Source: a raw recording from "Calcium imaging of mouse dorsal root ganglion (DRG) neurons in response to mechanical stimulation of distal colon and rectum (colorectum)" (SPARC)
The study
The authors image dorsal root ganglia (DRG), kept alive ex vivo and still connected to the mouse colorectum, to find which sensory neurons respond to mechanical and chemical stimulation of the gut and in which ganglia they lie.

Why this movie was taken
It is one of many recordings across mice, ganglia and stimuli, not chosen for what it shows. This is the L1 DRG of a female, 19.5 weeks, zymosan group. VGLUT2 sensory neurons express GCaMP6f (brighter when calcium rises); few serve the colon. The file name suggests graded colorectal distension (15 to 60 mmHg); onset times are not recorded. Top: widefield fluorescence, reduced in size. Bottom: same field, aligned, showing local rise over baseline relative to surroundings (black none, white 4%), lightly smoothed; it hides field-wide changes, and movement, focus shifts or debris can light it up. Rings or crescents during shifts are probably dust. One frame in 12 of 2100 was kept (175 frames, about 35 s, timed from this mouse's other recordings), so brief events can be missed. Scale unknown.

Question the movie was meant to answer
Do any neurons in this ganglion change their calcium signal during colorectal stimulation, and if so, where and when?

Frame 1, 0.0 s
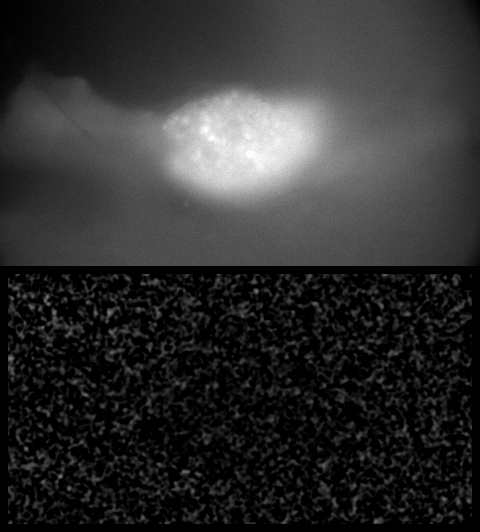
The L1 dorsal root ganglion is a cluster of sensory cell bodies, each sending one branch to the periphery and one to the spinal cord. The ganglion fills the bright oval, where GCaMP6f in VGLUT2 neurons makes somata show as packed round spots, sharpest along the upper margin and blurred elsewhere by tissue depth; the dimmer tissue on either side is probably root and nerve.

In colonic afferents generally, stretch of the gut wall opens mechanosensitive channels at the endings, and action potentials travel to the ganglion and invade the soma. Voltage-gated calcium channels open there, and GCaMP6f brightens within a fraction of a second, then fades over about a second or more. Distension should therefore light up only the few neurons that innervate the colorectum, with higher-threshold cells joining at higher pressure. Zymosan, a yeast wall preparation that can sensitise these afferents, may have lowered thresholds in this mouse.

The ganglion now appears to be at rest. A few somata near its centre are brighter than their neighbours, but one frame cannot separate high resting calcium from strong reporter expression or better focus. The change map shows only fine-grained noise, with no cell-sized rise inside the ganglion.

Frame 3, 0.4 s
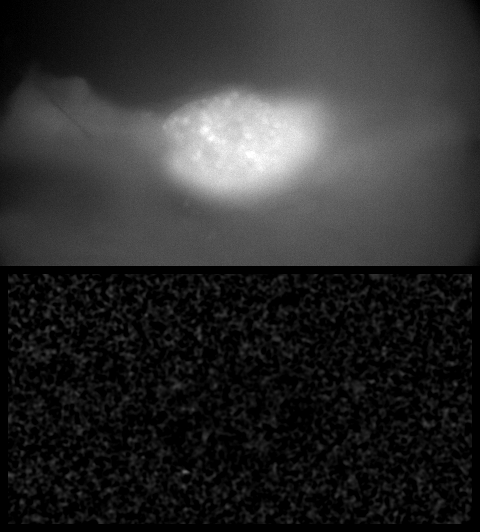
The ganglion stays at rest over these 0.4 s: no soma shows a calcium rise that stands out from the flicker between frames, so there is no sign yet of a distension-evoked volley reaching the cell bodies in view. The brighter somata near the centre keep their brightness relative to their neighbours. A soma that had just fired would probably have begun to dim, so this leans slightly toward steady differences in reporter level, resting calcium or focus, although the interval is too short to rule out a slow decay or sustained firing.

The one small spot that persists in the change map lies just outside the ganglion's lower edge, over a faint speck rather than a recognisable soma, so it is probably debris or slight movement and not a neuron responding. Silence here could mean that the gut is not yet distended, or that colonic afferents are too few or too deep to detect.

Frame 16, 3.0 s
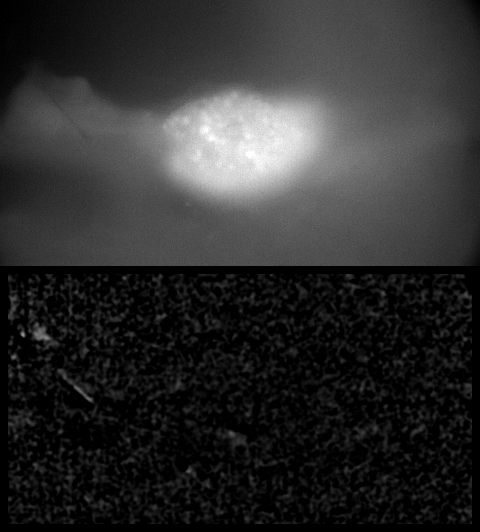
The tissue beside the ganglion, probably root or nerve, is shifting and deforming relative to the ganglion, and the sensory neurons are almost silent. Its dark crease traces a thin streak on the change map, faint at 1.6 s, gone at 2.2 s, then back and strongest at 3.0 s with a patch near the tissue's outer edge. A signal that follows a crease and comes and goes fits back-and-forth movement better than activity in axons. The pull could come from gut contraction, the start of distension or bath flow; these frames cannot say which.

Within the ganglion, a faint, compact rise near the middle at 1.0 to 1.2 s lasts under a second. It could be a weak calcium transient in one neuron, but it barely clears the noise. A broader, weak rise appears at 3.0 s toward the lower centre with a dark patch beside it, during the strongest movement, so slight displacement of the deeper tissue is the likelier cause there. A real afferent response should stay fixed to one soma, rise quickly and outlast the shift. The brighter somata remain steady over 3 s, further weakening the idea that they had just fired.

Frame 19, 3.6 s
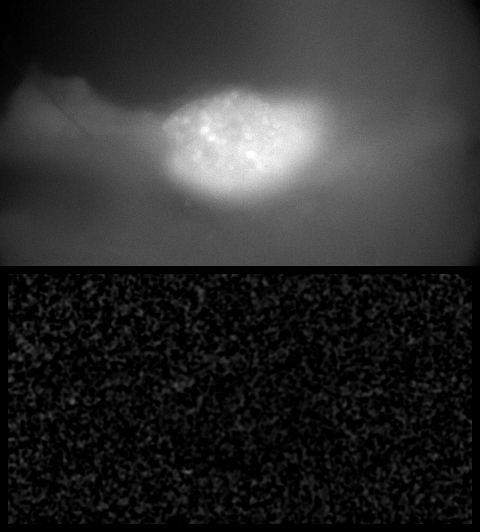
The tissue beside the ganglion springs back to its earlier position, and the sensory neurons show no calcium response. The crease signal weakens by 3.2 s and is gone by 3.4 s. The diffuse rise in the lower centre of the ganglion fades with it, and the somata stay equally sharp throughout. That shared timing supports the reading that the pull briefly displaced the deeper tissue there. The rise also vanished within about 0.4 s, quicker than a somatic GCaMP6f signal usually fades, although a very weak transient could sink into the noise that fast.

The recoil helps narrow the cause of the pull. Contractions of the colon wall usually build and relax over seconds or longer, and held distension should keep tension on the nerve, so a pulse of bath flow or a vibration now seems more likely. Nothing here shows that distension has begun.

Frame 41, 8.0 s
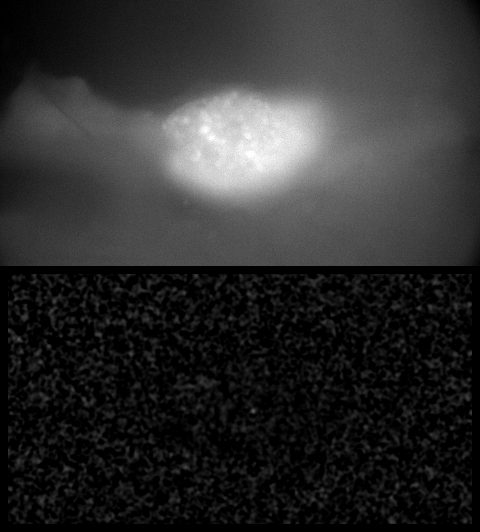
One sensory neuron near the middle of the ganglion is firing in short bursts, the first clear calcium response in this recording. A compact rise close to one of the bright somata starts at about 4.2 s, peaks at 4.8 s and has nearly faded by 5.8 s. A second, slightly stronger one starts at 6.6 s, peaks at 7.0 s and decays with a time constant of about 0.8 s, leaving a trace at 8.0 s. A rise within half a second and a smooth fade over 1 to 2 s is what GCaMP6f does in these somata after a few action potentials (PMC6513768).

The crease in the neighbouring tissue and the speck below the ganglion light up near 4.8 s too, but the second burst comes without either, so movement is not the cause. A flickering camera pixel is also unlikely: the rise is as wide as firing somata in an L6 ganglion of this study, and in two other recordings of this ganglion the same spot fires and keeps its place in the tissue when the field has shifted.

A lone, intermittent cell could be spontaneously active or a low-threshold colonic afferent. Without a known onset, neither can be tied to distension. The other neurons stay quiet until a weak, broad rise begins near the upper margin at about 8.0 s.

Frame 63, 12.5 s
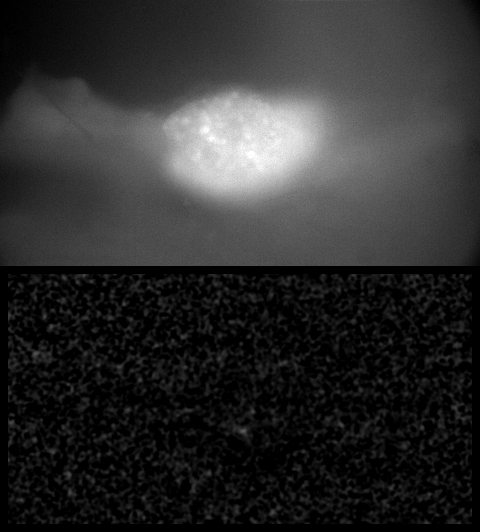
The neuron near the middle of the ganglion keeps firing in bursts, and a second, deeper neuron has probably joined it. The central soma brightens from 9.4 s to a peak at 10.1 s, falls by 10.9 s, peaks again at 11.5 s and then decays with a time constant of about 0.7 s, still leaving a trace at 12.5 s. These stereotyped fast rises and slower fades fit GCaMP6f after repeated short bursts of action potentials.

A broader, weaker rise in the upper ganglion, beside the brightest somata on the side of the creased tissue, climbs from about 8.0 s, holds from 9.0 to 9.9 s and fades by about 11 s. It is round, has no dark counterpart and comes while the ganglion stays in place, so movement explains it poorly. It is about twice as wide as the central soma, as an out-of-focus neuron would be, and its slow course suggests calcium summing over repeated spikes. The same site first brightens about 7.5 to 9 s into three other recordings of this ganglion, under distension or mucosal flow, which hints at a stimulus starting near this time.

A weak patch in the lower centre comes and goes with a dark partner, so slight tissue movement is likelier there. No larger group of neurons is recruited.

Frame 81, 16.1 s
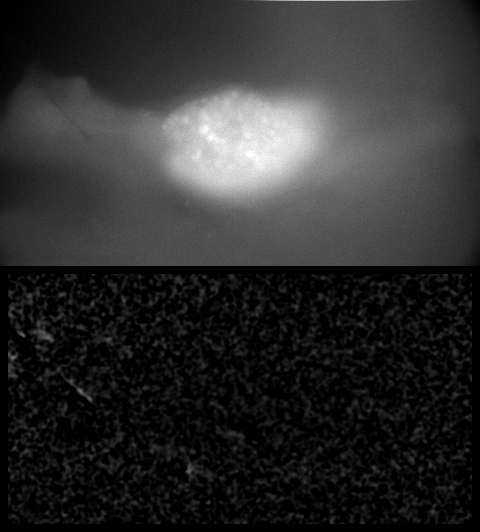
The central sensory neuron fires its strongest and longest burst so far. Its signal begins to rise at 13.1 s, peaks at 13.5 s, dips at 13.9 s, peaks again at 14.3 to 14.5 s and then decays with a time constant of about 0.6 s to a faint trace by 16.1 s. Two peaks on one long rise fit two groups of action potentials close enough for their GCaMP6f signals to sum, as happens in these somata above about 0.5 Hz (PMC6513768).

The upper-ganglion site, silent again since about 11 s, brightens faintly from 15.1 s. This is only about a third of its earlier rise, too weak to call a response alone.

The neighbouring tissue then begins another shift: its crease reappears at about 15.3 s and strengthens by 16.1 s, together with the outer patch and the speck below the ganglion. The burst came before this pull, so the pull did not cause it. The weak patch in the lower centre waxes and wanes without becoming a soma-shaped response. Without a recorded onset, the burst cannot be tied to distension.

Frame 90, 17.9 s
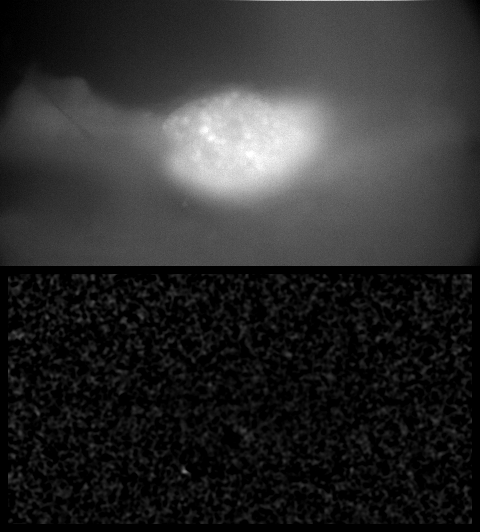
The tissue beside the ganglion completes another pull and relaxes, and the central neuron falls silent after its long burst. The crease signal peaks at 16.5 s, weakens through 16.9 s and is essentially gone by 17.7 s. The weak patch in the ganglion's lower centre strengthens at that same peak and fades as the tissue relaxes, which again ties it to movement rather than firing.

This pull builds and relaxes over about two seconds, more gradually than the recoil near 3 s. A slow gut contraction therefore deserves more weight than I gave it then, although drifting bath flow fits equally well. In an earlier preparation of this kind the bath held nifedipine, which suppresses gut contraction (PMC6513768); if it was used here, contraction is less likely.

Only the last of its calcium signal decays in the central neuron, so neither pull nor release evokes a new transient by 17.9 s. The faint upper-ganglion rise persists to about 17 s and then declines. The speck below the ganglion shifts slightly and brightens at 17.9 s after the crease has quietened, as loose debris would. The somata stay equally sharp, so loss of focus is unlikely to hide a response.

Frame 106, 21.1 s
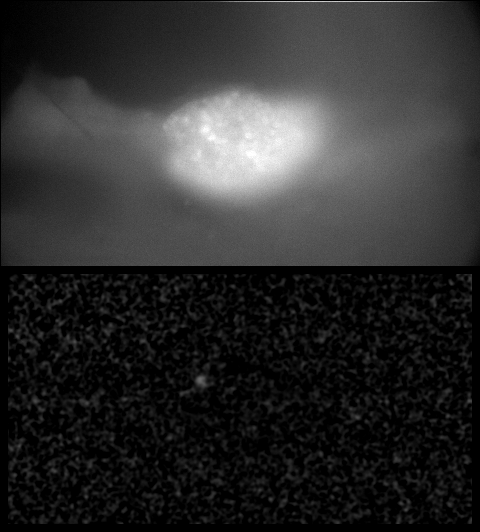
The whole ganglion shifts abruptly at about 19.6 s and stays displaced, and two neurons brighten as it does so; this is the first good sign of a distension step. The shift is roughly a quarter of a soma's width. A similar shift occurs in another distension recording of this ganglion, about 1 s earlier, but not in two mucosal-flow recordings, so the gut is probably pulling on the ganglion through its nerve.

The upper-ganglion site starts to brighten at about 19.7 s, reaches most of its height by 20.5 s and is strongest at 21.1 s. It is the place that rose near 9 s. The rise is round, has no dark partner, and the earlier one came without displacement, so an out-of-focus neuron firing repeatedly is likelier than movement. In the other distension recording it also brightens within a few tenths of a second of the shift.

The central neuron gives two small transients, one peaking at about 18.2 s and one at 19.7 s that fades by about 21 s while the ganglion stays displaced. The second could be a brief response to step onset, but the first shows the cell also fires on its own. The crease reappears at 18.5 and 19.9 s without a matching change in either neuron's course. No wider group is recruited.

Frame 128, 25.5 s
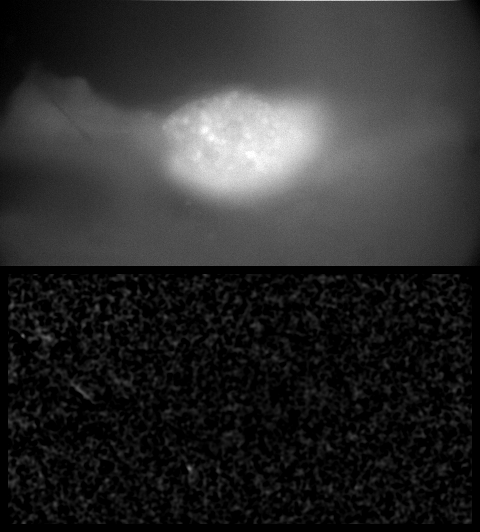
The upper-ganglion neuron's probable calcium response lasts as long as the ganglion is displaced and ends with it, which fits a held distension step. The rise falls to about two thirds of its peak by 22 s, dips near 23.3 s, recovers slightly at 23.9 s and then drops to near baseline by 25.3 s. The ganglion returns at about 24.3 s, so the displacement lasted a little under 5 s. In earlier work with this method, distension was applied as 5 s pressure steps (PMC6513768). A strong onset followed by a lower plateau is what an adapting stretch-sensitive afferent would give.

Movement remains a lesser alternative, since rise and displacement share their timing here. It does not explain the similar rise near 9 s, when the ganglion was still. The central neuron stays silent throughout, so it does not follow the held step.

The neighbouring tissue is pulled again, its crease faint at 23.3 s and strongest at 25.5 s. An elongated rise beside a bright soma in the lower centre at 24.7 s is weaker by 25.5 s. It has a dark partner, so displacement of that soma's edge is the likelier cause.

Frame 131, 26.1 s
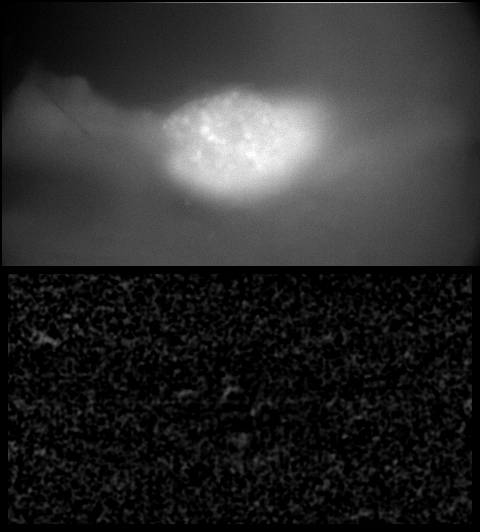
The whole ganglion is suddenly displaced again at about 26.0 s, about twice as far as before, and the central neuron begins a new calcium transient. The shift takes no more than about 0.2 s, so a new distension step is likelier than slow drift or gut contraction. It starts about 6.5 s after the previous one, as a second 5 s step after a short pause would.

A compact rise at the central neuron's place is already clear at 26.1 s. It comes with the shift, so the stretch may have triggered it, although this cell has also fired without any displacement. The upper-ganglion site brightens only slightly.

The thin arcs that appear in the middle of the ganglion and nearer the creased tissue are not recruited neurons. They outline no somata, and shadows of dust fixed in the optics would look like this when the tissue moves beneath them. The crease in the neighbouring tissue is still lit at 25.7 s and gone by 25.9 s, so that tissue relaxes just before the whole ganglion shifts.

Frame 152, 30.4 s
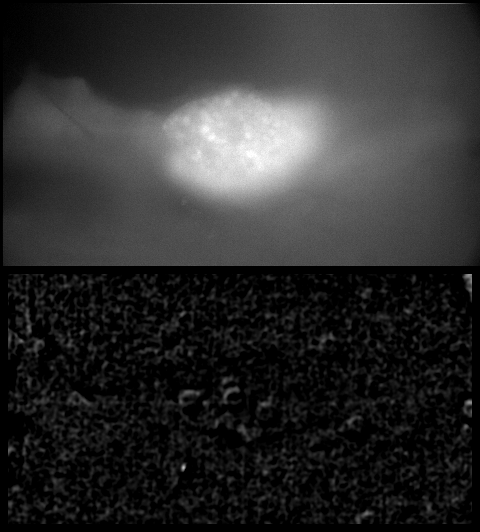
The ganglion is held displaced, and the central neuron completes a brief calcium transient at the start of this hold. Its rise peaks at about 26.3 s and fades over roughly a second while the displacement continues. That fast rise and decay in one soma fits a few action potentials at step onset better than movement, which would persist with the hold.

The displacement grows further by 28 s and stays through 30.4 s, well over 4 s. A large, held shift starting so abruptly is best explained by a stronger distension step, although pressure was not recorded. The upper-ganglion neuron brightens only weakly near 26.5 s and is back to baseline by about 29 s. If displacement alone made that site brighten, it should be brightest now, so this strengthens the case that its earlier rise was calcium. A stretch-sensitive afferent would be expected to fire more at higher pressure, so adaptation or loss of focus may be hiding its response.

The curved marks hold nearly the same shape and place, and similar ones lie outside the ganglion where there are no recognisable somata. Neurons firing together would brighten as filled, round cell bodies and fade individually, so these are dust shadows exposed by the shift. The central neuron is silent from about 27.5 s to 30.4 s.

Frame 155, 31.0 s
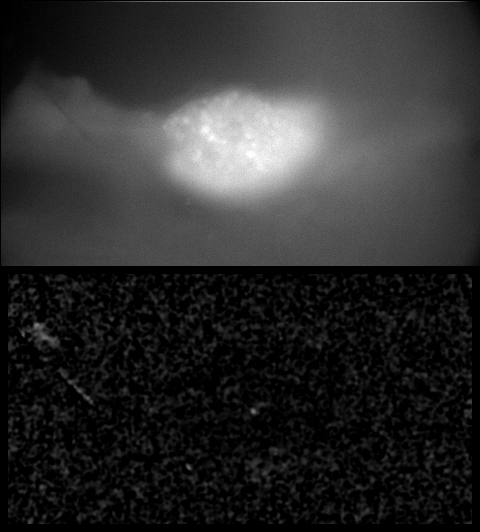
The ganglion begins to settle back, ending a displacement of roughly 5 s, and the central neuron fires again as it does so. The arcs weaken by 30.8 s and are largely gone by 31.0 s. Their joint disappearance supports dust shadows, since calcium in separate somata should decay at different rates. The length of the hold and the sharp release fit a distension step ending better than a gut contraction.

The central neuron's signal starts to rise at about 30.6 s and is strong by 31.0 s. It is as wide as this cell's earlier transients, so it is not part of the arc beside it. Firing at release could mean that the cell responds to changes in stretch rather than to held stretch, but the previous release near 24.3 s evoked nothing, so chance remains possible. The upper-ganglion site stays at baseline.

The neighbouring tissue's crease and outer patch light up at 31.0 s, so it is being pulled again as the ganglion settles. A faint mark near the crease at 30.4 s faded with the arcs and was probably another dust shadow.

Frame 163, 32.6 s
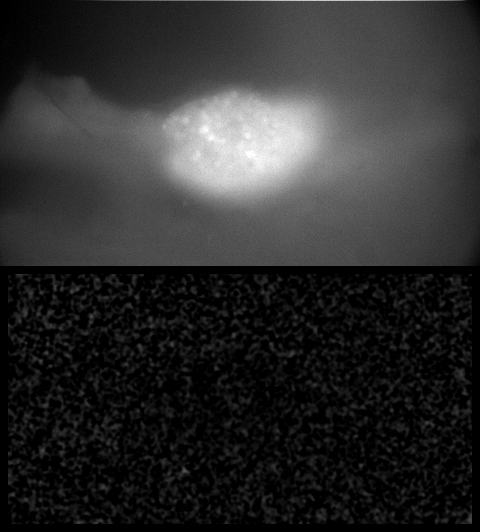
The tissue beside the ganglion relaxes from its latest pull, and the central neuron's last transient decays as the ganglion comes to rest. Its signal is near its peak at 31.1 s and fades with a time constant of about 0.6 s, leaving a trace at 31.8 s and nothing clear after 32 s. The smooth decay continues after the arcs have gone and the ganglion has stopped moving at about 31.5 s, as calcium clearance would and a movement effect would not.

The crease and outer patch are still clear at 31.2 s, weaken through 31.8 s and are gone by 32.0 s, apart from a faint streak at 32.4 s. A small, diffuse rise in the ganglion's lower centre at 31.6 s comes with the speck below the ganglion and fades by 32.0 s, so this again looks like movement rather than firing.

By 32.6 s no soma stands out from the noise. The ganglion lies close to where it was before the step. Other afferents excited by the displacement could have been missed if deep or weakly responsive, but none in view shows sustained activity after it.

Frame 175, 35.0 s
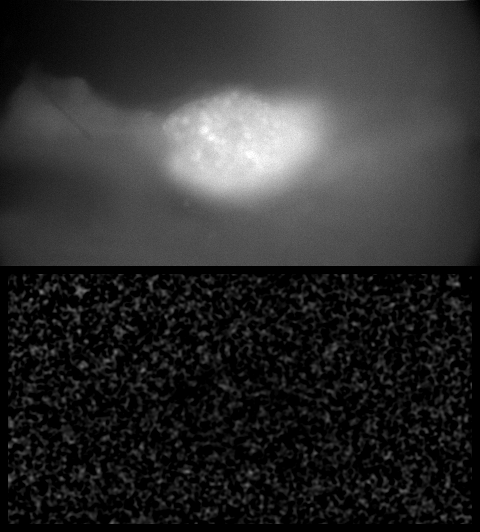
The ganglion ends the recording at rest, with no sensory neuron active after about 32 s. A short, elongated rise beside the bright soma in the lower centre at 33.0 s is nearly gone by 33.4 s. It has a dark area next to it and does not fill the soma, so a small displacement of that soma's edge is likelier than firing. Grain strengthens at 35.0 s both inside and outside the ganglion, so it is noise and not recruitment.

Over the whole 35 s, one central neuron fired clearly and repeatedly, mostly in bursts from 4.2 to about 15.5 s and then in brief transients. Two of these fell at the onsets of the held displacements and one at the last release. A second, probably deeper neuron in the upper ganglion was active from about 8 to 11 s and again for the first held displacement, but only weakly in the larger one. The displacements probably mark two distension steps, so the upper cell is the better candidate for a distension-sensitive afferent, while much of the central cell's firing looks spontaneous or tied to something else. Other colonic afferents may lie too deep, blurred or weakly activated to detect.

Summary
VGLUT2 sensory neurons in the L1 ganglion send one branch to the periphery and one to the spinal cord. In colonic afferents generally, gut stretch triggers action potentials that invade the soma, where calcium entry brightens GCaMP6f. Here most of the ganglion stayed quiet for 35 s, but one neuron clearly fired and a second probably did. A few central somata were bright from the start and remained so, which suggests stable differences in reporter level, resting calcium or focus.

A small neuron near the middle gave repeated fast rises that faded over about a second: near 4.8, 7.0, 10.1, 11.5 and 13.5 to 14.5 s, and more weakly near 18.2, 19.7, 26.3 and 31.0 s. A broader rise in the upper ganglion, probably an out-of-focus neuron, lasted from about 8 to 11 s and from 19.7 to about 25 s. The whole ganglion was displaced twice, from 19.6 to 24.3 s and, further, from 26.0 to about 31 s. The second exposed arcs that were dust shadows. The neighbouring tissue, probably root or nerve, was also pulled and relaxed repeatedly. No large group of neurons was recruited, and the ganglion ended at rest.

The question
Yes, at least one neuron changes its calcium signal, but its link to colorectal stimulation is only partly settled. The central neuron is certain: its transients have the shape of GCaMP6f signals and the width of a firing soma, and the same cell fires in other recordings of this ganglion. Its main bursts, from 4.2 to about 15.5 s, match no visible stimulus. Small transients at both displacement onsets may be evoked. The upper-ganglion rise is the best candidate for a distension response. It starts with the first displacement, is strongest at 21.1 s and ends soon after release, and it follows a similar displacement in a second distension recording. However, it is weak during the larger displacement. Both displacements last about 5 s, like the pressure steps of earlier work with this method (PMC6513768), and are absent from two mucosal-flow recordings, so they probably mark two distension steps. Earlier, weaker steps may have left no visible shift. Pressure was not recorded, and deep, weak or brief responses could have been missed.

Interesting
1. The ganglion itself seems to report the stimulus: it is displaced twice for about 5 s, further the second time. Distension probably tugs it through its nerve. I am fairly confident of the cause and sure of the movement. The briefer pulls on the neighbouring tissue (near 3, 16.5, 25.5 and 31 s) are less clear; bath flow or gut contraction could cause them. Recording gut pressure with video would test both.

2. The upper-ganglion rises near 9 and 21 s come from one site, which also brightens in three other recordings of this ganglion, first at about 7.5 to 9 s. It may be an afferent driven by gut stimulation. My confidence is moderate, because it is blurred and weak at the largest displacement. Refocusing on it during known pressure steps, with a calcium-insensitive reference fluorophore, would decide.

3. The central neuron fires mostly without a visible trigger. It could be spontaneously active, perhaps sensitised by zymosan, or respond to changes in gut stretch or flow. I am sure that it fires, not why. Recording before any stimulus, blocking conduction in the nerve and comparing vehicle-treated mice would separate these.

